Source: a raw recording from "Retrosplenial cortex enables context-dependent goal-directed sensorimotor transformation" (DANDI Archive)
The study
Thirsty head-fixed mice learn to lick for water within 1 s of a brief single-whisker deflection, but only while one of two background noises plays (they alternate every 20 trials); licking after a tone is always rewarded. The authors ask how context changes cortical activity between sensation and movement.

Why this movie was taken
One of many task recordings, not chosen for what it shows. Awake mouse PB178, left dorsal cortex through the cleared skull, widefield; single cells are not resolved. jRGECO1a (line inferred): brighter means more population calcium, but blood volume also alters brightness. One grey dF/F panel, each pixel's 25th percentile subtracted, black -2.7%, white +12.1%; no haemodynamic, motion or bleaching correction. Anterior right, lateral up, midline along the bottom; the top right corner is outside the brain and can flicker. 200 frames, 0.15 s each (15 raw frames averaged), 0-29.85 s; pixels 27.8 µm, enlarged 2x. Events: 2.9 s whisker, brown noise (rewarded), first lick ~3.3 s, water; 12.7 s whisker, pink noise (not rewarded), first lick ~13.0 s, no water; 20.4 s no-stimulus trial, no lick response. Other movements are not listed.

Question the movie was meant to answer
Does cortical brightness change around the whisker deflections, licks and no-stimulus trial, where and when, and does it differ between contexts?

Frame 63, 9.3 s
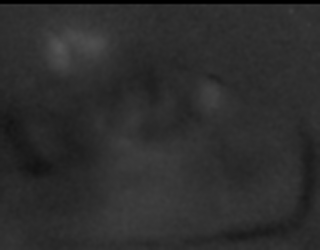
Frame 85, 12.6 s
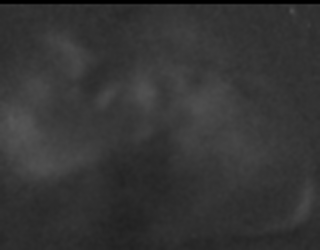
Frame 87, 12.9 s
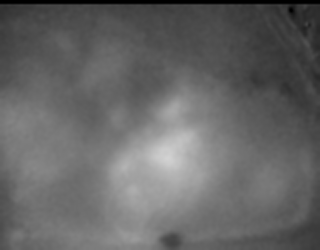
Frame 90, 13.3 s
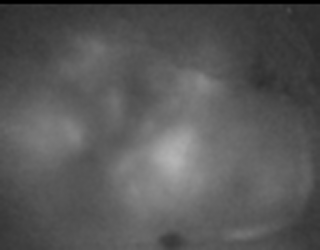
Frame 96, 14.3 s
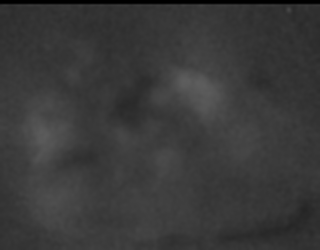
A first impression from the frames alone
Sustained posterolateral activity falls between the brown-noise and pink-noise trials and could be a response to the context switch. Seen: after a local trough at 8.7 s, two weak foci appear at 9.3 s. They merge into one compact focus near +5% at 9.8 s that is still clear at 10.9 s and largely spent by 11.6 s, while most other cortex is quiet. From the background: the 2.9 s trial has brown noise and the 12.7 s trial pink noise, so the background sound must change somewhere in this interval, although its time is not listed. Inference: this may be auditory cortex responding to the new noise rather than spontaneous firing, as the notes assumed. Similar foci at 2.5, 17.9 and 29.9 s, where no switch is known, limit confidence.

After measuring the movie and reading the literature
Auditory cortex flares between two background-noise blocks
Once, in one mouse, the hearing part of the cortex brightened abruptly and almost alone for two to three seconds, in the gap where the background noise must have changed; the study already reports that auditory cortex responds to such changes, but the time of this one is not given, and the only other clip with a change showed nothing comparable.

Two things limit this result. The time of the noise change is in neither the record nor the paper passages read, so the decisive alignment could not be run. And the only other clip with a change, PB185, showed no comparable event (0 of 1): its largest auditory step in that interval was 1.4%, while the same detector found its tone at 2.55%.

The event itself is real. Between a rewarded whisker trial in brown noise and an unrewarded one in pink noise, the auditory position rose from -0.9% at 9.15 s to +3.8% at 9.45 s and +4.4% at 9.75 s, sagged, rebounded to +2.4% at 10.95 s and was nearly gone by 11.55 s. Both humps share one site (r = 0.88). The first reader placed the start at a trough; the rise begins at 9.3 s.

Among six clips this is the largest step at that site (3.15%; other clips at most 2.56%, which is PB185's tone; single-context calcium clips at most 2.02%) and the longest run (3.15 s; others at most 2.25 s). The measure held for three disc sizes, but about 0.8% of the rise is recovery from the trough.

Could processing have made it? Averaging 15 raw frames blurs onset to 0.15 s and hides a 100 ms latency. Subtracting the 25th percentile shifts each pixel's level but cannot create a step. A 30 s excerpt makes one event look special, and no haemodynamic correction was applied. Motion is unlikely: shifts were at most 0.3 px and flicker was ordinary. The tdTomato clip reached 0.45%, in a different mouse.

The site, size and isolation favour a response to the noise change, about 55%. Against it, this mouse's brown-only clip shows strong foci at the same site at about 0-0.7, 5 and 21 s, without a switch, though with widespread activity, and PB185 has an unexplained focal peak at 7.65 s as large as its tone. Spontaneous or state-linked activity therefore gets 30%, another sound or small movement 12%.

If the account is right, its core is already published: the source paper reports auditory activation within 100 ms of transitions and, according to its caption, shows it in Figure 3-figure supplement 5A, which I could not view. A one-frame retrosplenial bump is compatible with the paper's direction effect but is no test. Human transients after noise changes average 670 ms. Only the two-humped, 2-3 s course was not found reported, from a single event.

The test: long auditory traces aligned to switch times in the NWB table, by direction, against matched within-block times.

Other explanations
1. Spontaneous or state-linked auditory event, about 30%. For: the same site brightens without a switch in the same mouse (about 0-0.7, 5 and 21 s in rec_16213888) and at 2.5 and 17.9 s here; PB185's switch interval shows nothing comparable. PB185 also has a focal peak of 2.5% at 7.65 s, above its 2.2% tone peak, with no listed event. Against: none of those combines this step, length and quiet surroundings.
2. Another sound (rig, vocalisation, self-made) or an unlisted small movement, about 12%. For: movements are not listed; auditory cortex neurons are modulated by whisker twitches (PMC13326863). Against: no image shift, no flicker, and no lasting rise in the lick-linked areas at onset, which does not exclude a twitch or a sound.
3. Blood, motion or display artefact, about 3%. For: no haemodynamic correction, and blood may add to the slow tail. Against: onset within about 0.3 s, no shift, tdTomato fixed-site step at most 0.45%; that is one clip, another mouse.
4. Rebound from the 8.1-9.2 s trough contributes about 0.8% of the disc-minus-ring rise but not the +3.1% overshoot.

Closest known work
Nearest: PMC13313688 (opened): same dataset and, for this direction, the same transition; reports average auditory activation within 100 ms. Differs: averaged on a short timescale. What is left as new is only a possible 2-3 s, two-humped course in one trial of unknown switch time.
PMC6555798 (opened in part): human auditory cortex gives a transient averaging 670 ms after background-noise changes; differs in species, method, foreground speech and duration.
PMC13326863 (opened in part): mouse auditory cortex neurons modulated by spontaneous and tone-triggered whisking; supports the movement rival; no noise switch.
PMC8057817, PMC13725235: auditory offset responses; seen in search results only, not opened.

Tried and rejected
Searching PB185's switch interval with the focus position allowed to vary: largest 1.4% (18.45 s), 1.2% (15.15 s).
Moving-position search: a run of 9.3 s appeared in rec_16213888, which contradicted my first claim that nothing of this length occurs elsewhere. It lies at the edge of the search area, (30%, 22%); at the fixed site the longest run there is 2.25 s. The claim is now narrowed to step, length and isolation at the fixed site.
Whole-map correlation with PB185's tone was uninformative (r = 0.05), the tone trial being widespread.
All-site search: the largest steps were mid-parietal, (52%, 62%), so the event is exceptional for auditory cortex, not for cortex as a whole.
Inferring the switch time from trial spacing: dropped, as the switch rule was not found.

